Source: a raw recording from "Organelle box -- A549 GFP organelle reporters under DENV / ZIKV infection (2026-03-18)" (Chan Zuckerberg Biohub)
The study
Live A549 human lung adenocarcinoma cells, with one GFP-tagged organelle marker per well, were imaged in 3D every 6 h on a spinning-disk confocal, in two uninfected wells, one Dengue-virus well and one Zika-virus well. The collection pairs organelle reporters with label-free phase volumes reconstructed from brightfield.

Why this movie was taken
It is one of 9 Zika fields (well D2) with the TOMM70 marker, alongside 8 Dengue and 16 uninfected fields; it was not chosen for what it shows. Left: GFP-TOMM70, marking the mitochondrial outer membrane, as a maximum projection that may not span the whole cell depth (gamma 0.7, fixed contrast; the brightest parts can saturate). Right: phase, one plane of the same field. Scale 0.353 µm per pixel. There are only 4 frames, at 0, 6, 12 and 18 h after the first; filming began a few hours after virus was added, dose not given. No channel reports which cells are infected. Cells can move, divide or detach unseen between frames. Bleaching, drift and focus are uncorrected, and fields of one well may overlap and are not independent replicates.

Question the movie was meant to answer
Do the mitochondrial reporter's distribution, shape or brightness, or the cells' form and number, change over 18 h in the Zika-virus well, and do any changes differ from those in uninfected wells?

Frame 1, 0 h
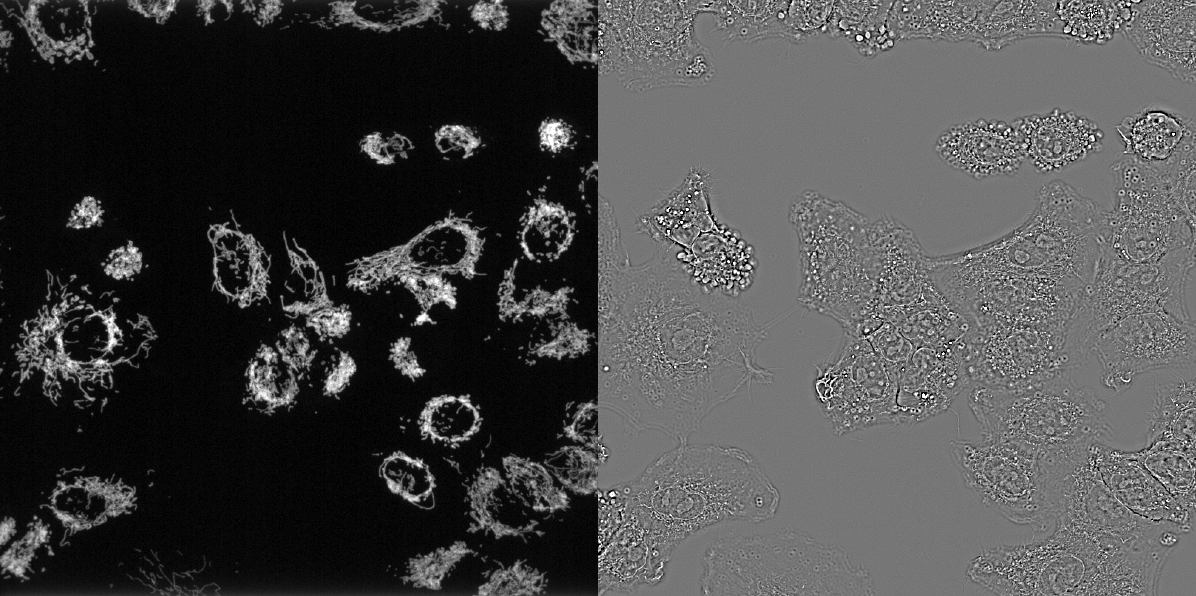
These A549 lung epithelial cells carry their mitochondria as a network that fission and fusion constantly reshape and that motors move along microtubules. TOMM70 sits in the outer membrane as an import receptor, particularly for carrier proteins bound for the inner membrane, and in other work it also links the antiviral adaptor MAVS to downstream interferon signalling [PMC7583919]. Zika virus replicates on remodelled ER, which contacts mitochondria. For Zika alone, published work reports fragmentation in trophoblast cells and elongation in mesenchymal stem cells [PMC10539660], so either outcome is plausible here.

At this first time point the cells are attached, in islands with open substrate between them, and their mitochondria already differ widely. One spread cell runs long, parallel tubules from a perinuclear cage into its tapered end, and another, very flat and thinly spread beside the left-hand granular pair, sends tubules outward from a bright ring around its nucleus. Many neighbours instead hold short, crowded mitochondria close to the nucleus. The small, granular cell pairs and one rounded cell have compact, bright clusters, partly because thicker cells stack mitochondria in the projection. They could be recently divided, poorly spread or stressed.

Because infection is not marked, this variety is the baseline, not evidence of a viral effect. The test is whether the mix shifts over time and beyond that in uninfected wells.

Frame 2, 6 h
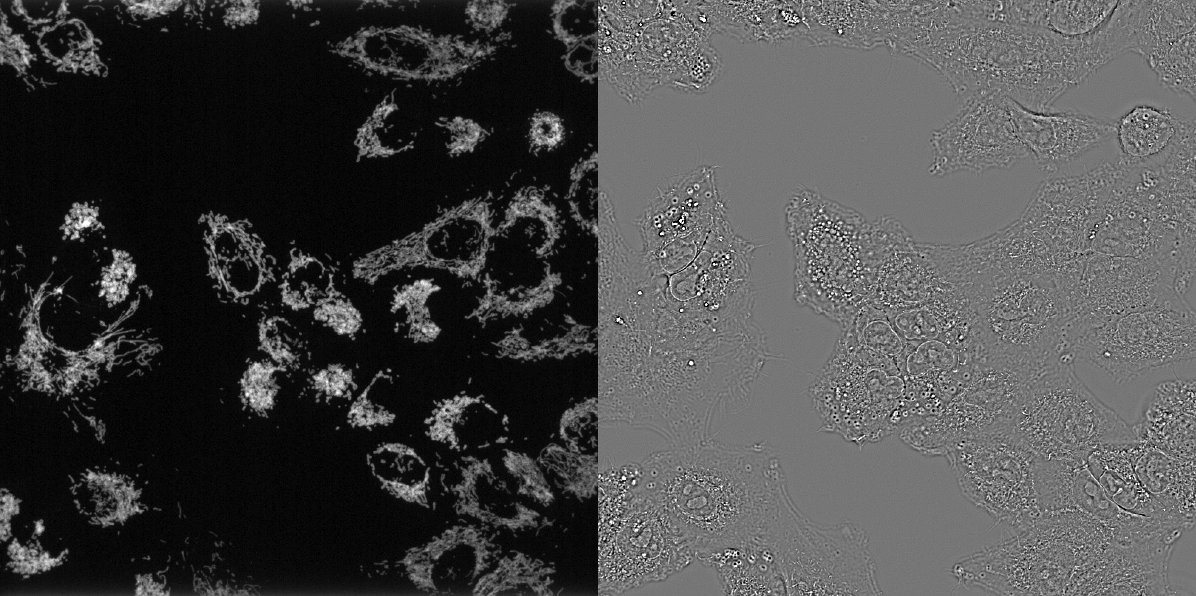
The cells spread, and their mitochondria redistribute and begin to shorten in places; no cell death is evident. The upper granular pair has flattened into angular, smoother cells, with one cell's mitochondria opening into an arc. That favours incomplete spreading or recent division over irreversible stress for this pair. The left-hand pair has also spread but keeps coarse vesicles and compact mitochondria, and the rounded cell stays rounded.

In the large flat cell and in a cell of the lower island, mitochondria that encircled the nucleus now lie mostly to one side, as a crescent. The flat cell's own nucleus fills the hollow of its crescent, with the spreading pair against its far side, so crowding by these neighbours could contribute, as could microtubule transport around a shifting centrosome or moving nucleus. Virus-remodelled ER beside the nucleus is possible elsewhere, but no marker here shows it.

In the central island, the cell beside the one at the outer tip has exchanged long, straight tubules for a ring of short rods, so fission has probably gained on fusion there; the tip cell keeps a linked ring. The tapered cell retains its parallel array, though its tubules look shorter and are about a third dimmer. That may reflect some fission or simply poorer visibility in a flatter cell. Across the field, reporter signal per mitochondrial area falls by about a fifth while the total falls by less than a tenth, which fits spreading better than heavy bleaching.

Without field-wide collapse, these cell-by-cell changes don't yet indicate a Zika effect.

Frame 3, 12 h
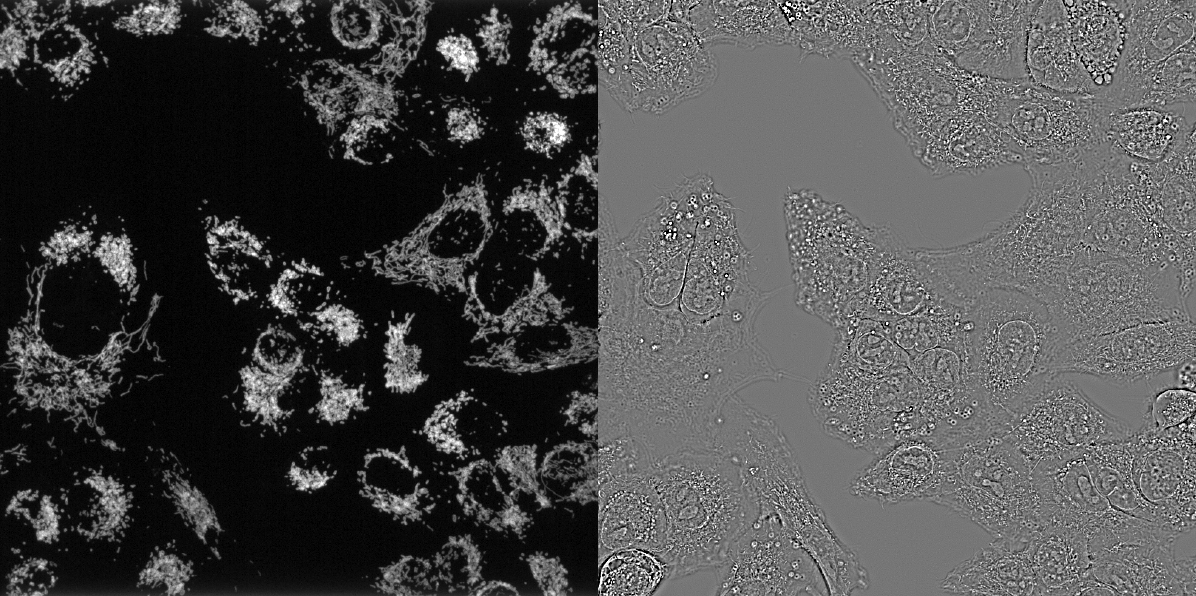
The mitochondrial populations are diverging. In the central island, the linked outer-membrane ring of the cell at the outer tip has broken into separate rods and beads, and its neighbour, already shortened at 6 h, is now mostly detached pieces. Fission probably now outpaces fusion there; Zika replication could drive this, but so could metabolic or light stress. The tapered cell instead drew in and broadened its mitochondrial extension, and its tubules are again long, branched and well linked, so any shortening at 6 h was temporary or only apparent. The reporter signal of the whole field has risen by about half since 6 h, mainly because mitochondria cover more area but also because several clusters are brighter. This argues against bleaching as the main effect and fits growth, compaction, thicker cells or more reporter.

The upper island has advanced into open substrate, and its rounded cell has become angular, though its mitochondria remain punctate. The left-hand pair has pushed further against the flat cell: the pair's two nuclei now lie beside the flat cell's own nucleus, and the flat cell's tubules curve round all three. Pressure or overlap from neighbours therefore explains much of that cell's large mitochondria-free zone, without any need for viral membranes. A rounded, granular cell at the lower edge could be mitotic or stressed. The island's fragmentation merits comparison with uninfected wells.

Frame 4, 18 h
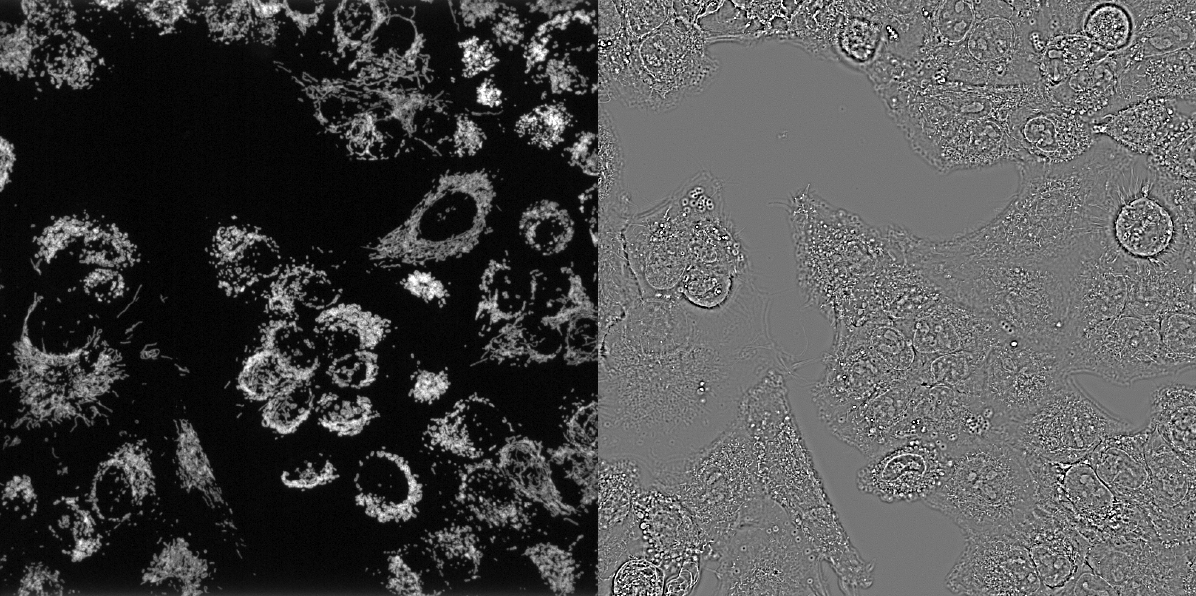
By 18 h cell division accounts for much of the island's remodelling. A cell on the right that was flat at 12 h has rounded up, about 20 µm across, on retraction fibres, with short mitochondria ringing a clear centre. This suits mitosis, when CDK1-activated Drp1 normally drives fission [PMC10378656]. Beside the central island, one elongated cluster has given way to two compact clusters about 35 µm apart, probably daughters of an unseen division. In the island's lower part, four cells have become about six, each with its own nucleus and mitochondrial territory, so two more divisions there are likely. More cells are also rounded along the upper edge, and a small rounded cell has appeared within the left-hand pair.

These island cells hold short, often thick mitochondria, some with hollow outlines, bent around rounded clear zones. The zones coincide with nuclei, whose envelopes and nucleoli show in phase, so the curving is the ordinary perinuclear arrangement of small, crowded cells; remodelled ER is not needed to explain it. Hollow outer-membrane profiles could reflect swelling or donut formation, as in metabolic stress, or tight loops that are not fully resolved. The cell at the outer tip, where no division is evident, has fragmented further, so division does not explain everything.

The tapered cell keeps a tubular network and the flat cell its radiating tubules, so fragmentation is not field-wide. A rounded, granular cell persists at the lower edge; if it is the same one, stress fits better than brief mitosis. Without infection labels, a Zika effect remains possible but unproven.

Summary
These A549 cells set mitochondrial form by balancing fission and fusion, while microtubule motors and the cells' own shape set its position. At 0 h, attached islands already contained tubular networks, perinuclear rings and compact clusters. By 6 h the cells had spread: the upper granular pair's mitochondria opened out, those of several other cells gathered to one side of the nucleus, and one central-island cell had lost its long tubules. By 12 h the ring in the cell at that island's outer tip had broken into rods and beads, so fission probably outpaced fusion there, while the upper island advanced into open substrate. By 18 h divisions had probably added cells: about six nuclei lay where the lower central island had held four, one elongated cluster had become two, and one cell had rounded on retraction fibres. Short mitochondria curved around these nuclei. The tapered cell ended with its network intact, as did most of the flat cell. The system therefore diverged cell by cell, with neither wholesale mitochondrial collapse nor widespread cell loss.

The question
Partly answered. In this field, mitochondrial shape and distribution change, cells spread, migrate and probably divide, and there is no sign of net loss.

Growth matches uninfected wells. Cells cover about 64% of the field at 0 h and 81% at 18 h, against gains of 13 to 19 percentage points in three uninfected fields. Mitochondrial area rises about 52% (50 to 55% uninfected) and total reporter signal about 45% (37 to 38%), after a small dip at 6 h. Brightness therefore gives no evidence of a Zika effect.

Shape may differ. The average length of connected mitochondrial pieces falls 23% here and 30 and 35% in two other fields of the same Zika well, but changes by -12, +1 and -1% in the uninfected fields. The direction holds at several detection thresholds, yet the effect is small, the final values overlap between wells, and crowding can merge or hide pieces. All the Zika fields come from one well and infected cells are unmarked, so a well effect cannot be separated from infection. The result is suggestive, in the fragmentation direction reported for Zika in other cells (trophoblast [PMC10539660]; retinal pigment epithelium [PMC7381349]), not proof.

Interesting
1. The cell at the central island's outer tip fragments (12 and 18 h) while the nearby tapered cell ends well networked. Infection of only some cells could cause this, as could differences in cell cycle or metabolism. The contrast is clear, its cause unknown. Staining for viral envelope protein or dsRNA after the last frame, with the same scoring in uninfected fields, would test it.

2. Mitochondria curve around clear zones in several island cells (18 h). Phase shows nuclei in these zones, and uninfected cells hold similar crescents and rings, so I am fairly confident the arrangement is not a viral signature. Thick, ring-like mitochondria also occur in uninfected cells. Whether remodelled ER indents any of the nuclei would need ER and NS3 or dsRNA labels in full 3D stacks.

3. The probable daughters carry compact mitochondria, and the rounded cell has short ones (18 h). Division may therefore account for some of the fragmentation, although the divisions themselves were unseen and the tip cell fragmented without evident division. Imaging every 10 minutes with a histone marker would show whether networks re-form after mitosis, and whether Zika delays this.

